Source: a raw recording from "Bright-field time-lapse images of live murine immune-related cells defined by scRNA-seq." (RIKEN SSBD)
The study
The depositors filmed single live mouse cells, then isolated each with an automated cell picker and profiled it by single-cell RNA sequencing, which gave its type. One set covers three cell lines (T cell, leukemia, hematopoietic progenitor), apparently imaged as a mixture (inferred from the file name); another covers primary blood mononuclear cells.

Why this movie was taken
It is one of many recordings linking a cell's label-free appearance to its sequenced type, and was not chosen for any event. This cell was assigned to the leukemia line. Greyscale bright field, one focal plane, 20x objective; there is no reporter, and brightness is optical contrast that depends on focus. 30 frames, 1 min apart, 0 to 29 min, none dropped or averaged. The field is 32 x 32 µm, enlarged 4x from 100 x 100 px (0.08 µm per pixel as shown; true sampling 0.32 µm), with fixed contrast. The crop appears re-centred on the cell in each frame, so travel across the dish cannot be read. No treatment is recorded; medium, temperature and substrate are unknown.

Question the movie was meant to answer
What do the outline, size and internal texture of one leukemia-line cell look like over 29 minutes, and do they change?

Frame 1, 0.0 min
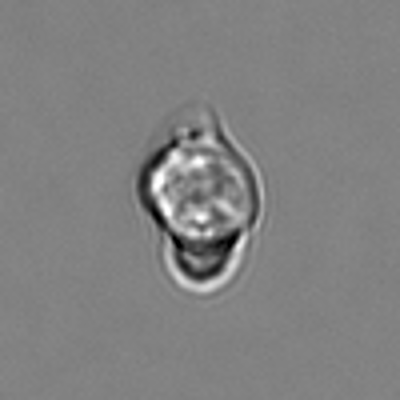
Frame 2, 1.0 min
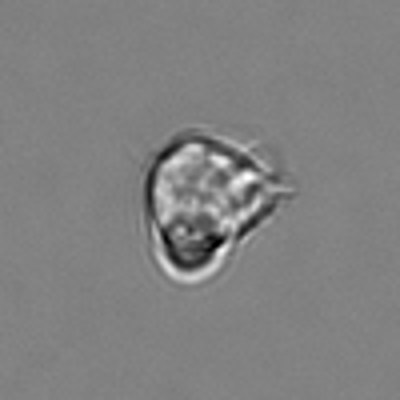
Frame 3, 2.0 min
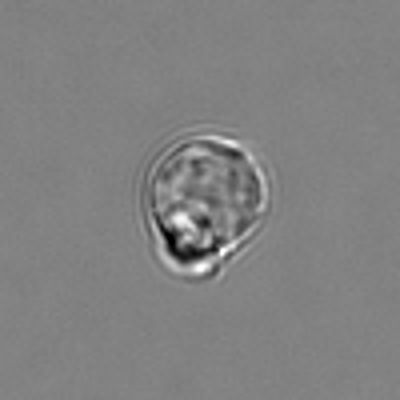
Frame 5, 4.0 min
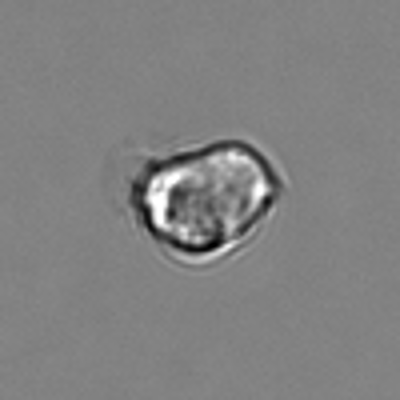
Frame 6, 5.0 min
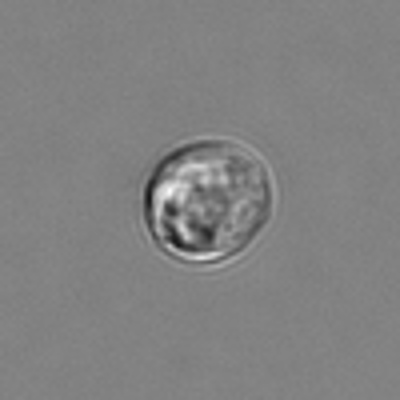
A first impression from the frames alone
The protrusion site often steps round the cell in the same direction (clockwise as displayed). The notes treat early protrusion sites as scattered. Read as angles, several runs share one handedness: extension at one pole, then spike a quarter-turn clockwise, then taut straight flank further round (frames 1-3); broad lobe, tapered pole, crumpled patch (frames 9-12); cone at 12 min, then fringe and stalk, flank tuft, pole tuft, and stalk on the far side of that pole (frames 13-22); and forked stalk to flank tuft (frames 28-29). Counterexamples exist: two spikes at 10 min, a jump back at 12 min, opposite-side ruffles at 6-7 min and a small reverse step at 21-22 min. In other amoeboid cells, protrusion can travel sideways as cortical actin waves. A preferred direction here, by a wave or by turning of the whole cell, is inference from one cell sampled once a minute, and image mirroring is unknown.

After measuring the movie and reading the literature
No clockwise habit: the cell just steers
The spikes and ruffles of this mouse leukemia cell, and of two sister cells, step clockwise and anticlockwise equally often (33 against 33), while staying on the side opposite a blunt rear end, as expected of an ordinary crawling white blood cell.

The tests that would settle the mechanism, fast F-actin imaging and the cell's path across the dish, cannot be run on this movie. What can be tested is whether the protrusion site prefers one direction round the cell.

It does not, as far as these cells show. I shuffled, rotated and mirrored every frame of three leukemia-cell movies and scored the ragged front and blunt rear before decoding the order. Blinding was imperfect. In consecutive minutes the main cell took 10 clockwise and 8 anticlockwise steps, its sisters 12 vs 12 and 11 vs 13: 33 against 33. The reader's local runs are visible, including a net +195 deg from frame 13 to 22, but 51% of random sign-flips of the same steps contain a clockwise run as long.

Some measurements lean the other way. Filling ambiguous frames in the reader's favour gives 14 vs 10, and leaving out the largest jumps gives 12 vs 7. One sister cell has a net clockwise change that is unusual against shuffled order, though not against sign-flips. Power is low: a drift of 20 deg/min would be caught 15% of the time. A weak bias is not excluded.

The sites are not random either. The front lay more than 90 deg from the blunt end in 81 of 81 frames where both could be scored, in three of three cells, and the two ends stepped together (correlations 0.64-0.74). I read this as a crawling cell with leading edge and uropod whose axis turns either way. That is inference: both ends were judged in the same image, the automatic rear measure agrees only loosely, and rolling would also make the ends move together, although late frames keep a fixed blunt pole. In the best clockwise run the rear turned only about 83 deg of the front's 195, so turning explains part of it. I found no right-left alternation beyond chance.

Re-centring hides travel but not angle; mirroring would only swap the sign. One-minute snapshots could hide a fast wave, since those in non-adherent Dictyostelium run at about 35 um/min (PMC3305346).

In the progenitor cell a lobe does sweep about 318 deg clockwise, so a slow sweep is visible at this sampling. Its handedness test is borderline (p 0.067), and it is one cell of another line.

The record has no analysis of this and I found no paper for it. The nearest known result I opened is steering of HL-60 fronts through their lateral edges, in either direction (PMC10553818). Nothing new is established here.

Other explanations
1. Weak clockwise bias: about 10%. For: 14 vs 10 with favourable filling, 12 vs 7 without large steps, the other2 shuffle result. Against: 33 vs 33 pooled. Not excluded below roughly 40 deg/min in the main cell.
2. Fast lateral cortical wave aliased by 1-min sampling as main cause: about 6%. Untestable here: waves of about 35 um/min in non-adherent Dictyostelium (PMC3305346) would cross much of this perimeter between frames. Against: front position is correlated minute to minute.
3. Passive rolling or spinning of the whole cell: about 3%. For: front and rear steps are correlated, which rolling also predicts, and texture shifts are mostly clockwise at frames 16-23. Against: texture rotations are mixed in sign and poorly matched (0.08-0.65), and the rear stays at 229-271 deg in frames 19-30. Not fully excluded early on.
4. Image artefact: about 1%. No repeated frames (minimum frame difference 4.3 grey levels) and none averaged or dropped (record). Re-centring removes translation but not angle; a shifted centre would add angular error, not handedness. Mirroring is unknown and would only swap the sign. Selecting runs from 1-min snapshots, with ambiguous two-spike frames, is what could produce the reader's impression.

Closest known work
Nearest opened: PMC10553818 (passages). HL-60 neutrophil-like cells steer their front through its lateral edges, and light on one edge drives continuous clockwise or anticlockwise turning. Same: leukocyte-type front steering with an insensitive back. Differs: optogenetics and fluorescent reporters.
PMC2668753 (opened, passages): Dictyostelium pseudopods split at about 55 deg in right/left alternation; de novo ones nearly random. Same: ordered sites without net handedness. Differs: finer tracking, about 2000 pseudopods, and the alternation, which I did not find here.
PMC3305346 (opened, passages): protrusions travel front to back on roughly alternating sides, about 35 um/min when non-adherent. Same: lateral travel in amoeboid cells. Differs: seconds-scale sampling, not one-handed.
PMC3914813 (opened, passages): models transient lamellipodia and cites lateral waves in spreading cells. Differs: modelling, adherent cells.
PMC7010256, PMC2808253 (abstracts only): leading edge and uropod in CLL and T cells. PMC10942803 (abstract only): handedness of myoblasts on ring patterns.
Left as new: nothing established beyond one more label-free example of steering.

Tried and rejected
Automatic outline-tip tracking jumps between front, rear and noise. The halo rear angle is focus-sensitive and agrees with manual R within 45 deg in only 51 of 84 frames, so it is a weak check. Texture rotation works on the round cell other4 (printed correlations 0.64-0.89, near-zero rotation) but is poorly correlated in the main movie. A syntax error stopped; rerun as a check. The two-sided 8-step window test fails to detect the visible other8 sweep (p 1.0), so it carries no weight; the step-size test detects it (19 vs 89 deg, p<0.0001), but the sign-flip handedness test there is only borderline (0.067). Right-left alternation was tested and not found in 3 of 3 cells.

